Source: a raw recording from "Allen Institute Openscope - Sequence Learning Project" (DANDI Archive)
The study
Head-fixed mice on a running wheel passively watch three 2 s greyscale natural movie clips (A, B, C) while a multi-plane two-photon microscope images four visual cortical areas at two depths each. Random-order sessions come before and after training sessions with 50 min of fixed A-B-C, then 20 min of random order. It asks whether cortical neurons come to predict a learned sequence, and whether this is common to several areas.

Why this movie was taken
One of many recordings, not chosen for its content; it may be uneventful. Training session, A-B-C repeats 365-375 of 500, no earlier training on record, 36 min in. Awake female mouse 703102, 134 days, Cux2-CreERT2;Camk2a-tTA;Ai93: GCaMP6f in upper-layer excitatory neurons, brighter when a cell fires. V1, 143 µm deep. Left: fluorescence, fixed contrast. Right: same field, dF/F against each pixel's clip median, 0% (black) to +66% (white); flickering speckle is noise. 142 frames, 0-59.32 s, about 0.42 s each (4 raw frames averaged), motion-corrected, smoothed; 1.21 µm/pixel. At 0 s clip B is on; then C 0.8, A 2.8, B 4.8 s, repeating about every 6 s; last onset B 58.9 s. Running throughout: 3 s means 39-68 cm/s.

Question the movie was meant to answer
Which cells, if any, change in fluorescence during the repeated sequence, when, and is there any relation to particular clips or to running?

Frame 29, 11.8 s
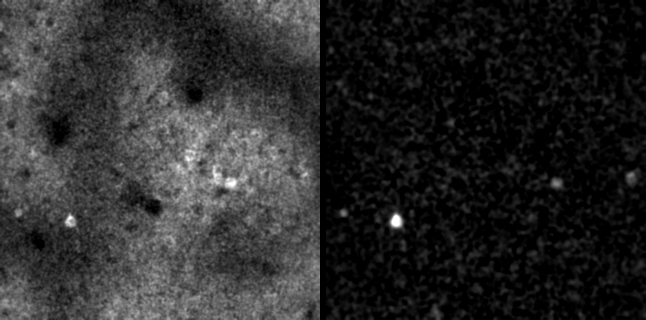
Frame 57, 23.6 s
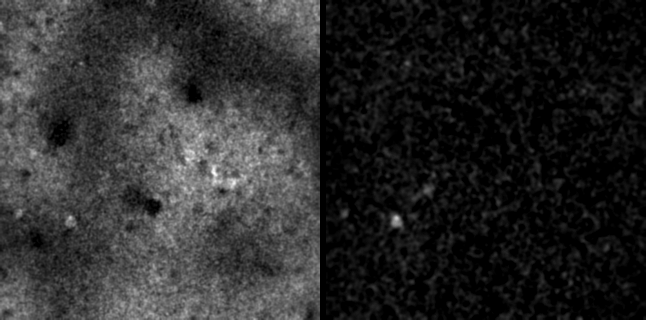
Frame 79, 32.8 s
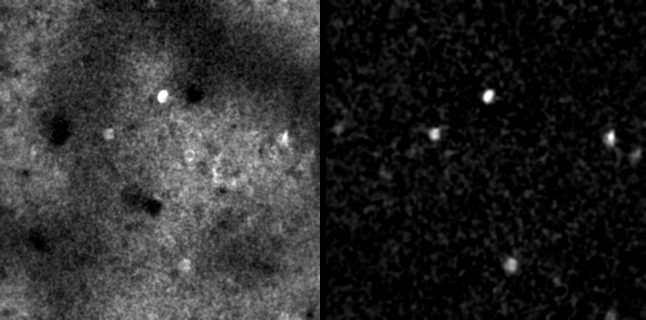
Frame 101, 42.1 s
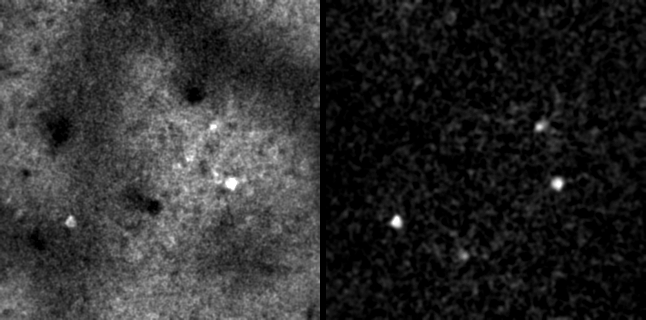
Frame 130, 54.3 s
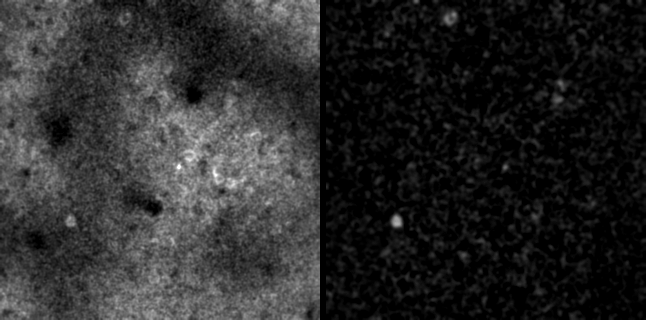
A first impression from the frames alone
Late A is not silent: a faint, scattered ensemble recurs there while the neuropil is at its lowest. Seen: at 10.1 s, 40.4 s and 52.2 s (1.3-1.55 s into A) the same places are raised. They are the first left-margin soma, an upper-right soma and an elongated spot between the left-hand vessel and the centre. The second left-margin neighbour joins at 40.4 s (faintly) and 52.2 s. The first left-margin soma is also weakly raised at 28.6 s, and the earlier notes record both neighbours at 58.1 s. The notes and summary call 10.1-10.5, 40.4 and 52.6 s almost silent. Inference: a weak but repeatable ensemble may be tuned to late-A images, or may lead into B, since its left-margin pair lies next to the cell that fires at B onset. Because the neuropil is low, it cannot be creating these spots by contamination. The 40.4 s signals are close to the noise.

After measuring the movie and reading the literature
Brain cells fire together late in clip A
In one mouse watching three short film clips in a fixed loop, four spots in visual cortex brighten about 1.3 seconds into clip A on 6 to 10 of 10 repeats, and two weeks later, in random order, three of them still do so on 3 or 4 of 8 showings of A, including showings not followed by clip B.

The first reader saw faint spots late in clip A on a few repeats and asked whether a weak ensemble is tuned to late-A images or leads into B. The spots are real and more regular than described. About 1.3 s into A the first left-margin soma brightens on 10 of 10 repeats, the upper-right soma on 8, the second left-margin soma on 7 and an elongated spot on 6. In the same window of the other clips the count is 0 of 20 for each. Rotating frames within each cycle never reproduced the locking in 20,000 tries. Neuropil is then at its trough, so contamination has the wrong sign, and image shifts stay within 0.1 px. The elongated spot sits on a vessel edge and no cell body is resolved there. Averaging four raw frames blurs timing to about 0.4 s but cannot create locking to the clip (inference). Late A is not silent, but it is not special either: reproducible spots occupy every part of the cycle.

Two later recordings of the same mouse show the same tissue. Eight days on, in fixed order, the four places again fired only around late A, on 4 to 7 of 10 repeats. Fourteen days on, in random order, three of them responded on 4, 4 and 3 of 8 showings of A and never in the same window of 22 other slots; the upper-right one did not respond (0 of 8), perhaps because it was out of focus.

Does B matter? When C followed A the pooled response was clear (3 trials, p=0.0005), so B need not follow. The evidence is thin: both A-then-grey showings failed, and without the two strongest trials the not-followed-by-B effect is no longer significant (p=0.085). Equal responses with and without B are not shown. The best reading is a response to something late in A. Since the order was random, what came next could not have driven it, but a fixed expectation learned over many sessions could. Which image feature is responsible is untested, as are eye position, the remaining repeats and an untrained session.

The nearest known work, PMC8397750, describes such brief, time-stable, gain-variable episodes in mouse V1; what is added is one instance in one mouse. The record holds no such result and no paper was found. Joint failures of these places on two day-142 repeats are a weak lead: the correlation falls from 0.51 to 0.20 without them. This is real but ordinary natural-movie coding.

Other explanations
1. Lead-in to or prediction of B (about 8%). For: precedes B by about 0.7 s; L1 lies about 14 px (17 µm) from the B-onset cell; 0/2 A-then-grey trials responded. Against: A-then-C trials responded (L2 3/3, L1 2/3, EL 2/3), and order was random so the mouse could not know what came next; L1 size does not predict the B-onset response (rho -0.15, p=0.70, n=9). A fixed, outcome-blind expectation after long training survives.
2. Noise or selection (<1%). Against: rotation null; same pre-fixed places in two later movies.
3. Motion, vessel or neuropil (<2% for L1, L2, UR; about 5% for EL, on a vessel edge). Against: shifts <=0.1 px; wrong sign for neuropil; far vessel side falls.
4. Running (<2%). Against: constant running in the main movie, none in the two later movies (metadata); 3 s speed bins are too coarse to test phase locking.
5. Screen light leak (<1%). Against: local spots only.

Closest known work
Nearest: PMC8397750 (Xia 2021; opened). Same: V1 L2/3 excitatory cells answer repeated natural movies with sparse, short episodes (median 0.66 s), timing stable over weeks, gain unstable, episodes overlapping between cells. Differs: 30 s movie, no A-B-C order, no random-order test. Left as new: only this instance, four places in one mouse checked in fixed and random order.
PMC8397766 (Marks & Goard 2021; passages opened): sparse movie responses, peaks gained and lost over weeks; no sequence manipulation.
PMC10619982 (Purandare & Mehta 2023; passages opened): nearly all V1 units have brief movie-fields, also without running; electrophysiology.
PMC10849505 (passages opened): trained ABCD gratings in L2/3; time fields, no significant substitution errors, pre-sequence ramping already at baseline; 250 ms gratings, not movies.
PMC8967903, PMC9481246 (abstracts only): behavioural state alters responses and apparent drift.

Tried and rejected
- Vessel-edge movement as the source of EL: not supported.
- L1 size predicting the next B-onset response: no relation.
- My earlier wording that responses are equal with and without B: withdrawn; 3 versus 5 trials cannot show it, and A-then-grey is 0/2.
- UR loss as drift: withdrawn as a claim; focus or depth may explain it.
- Running explaining late-A size: 39-57 cm/s in 3 s bins, too coarse to say more.
- Late A as a specially populated phase: no; automated spots occur in every 0.5 s bin (74 versus null 2-16; not a cell count).
- Frame timing as the cause of the joint failures: first-frame phases (1.39, 1.17 s) match successful repeats.
- Averaging and excerpting: 4-frame averaging and smoothing blur times to about 0.4 s and can merge neighbours, and a median baseline cannot create phase locking; the 59 s excerpt is 10 of 500 repeats, so the rate over the session is unknown (inference).

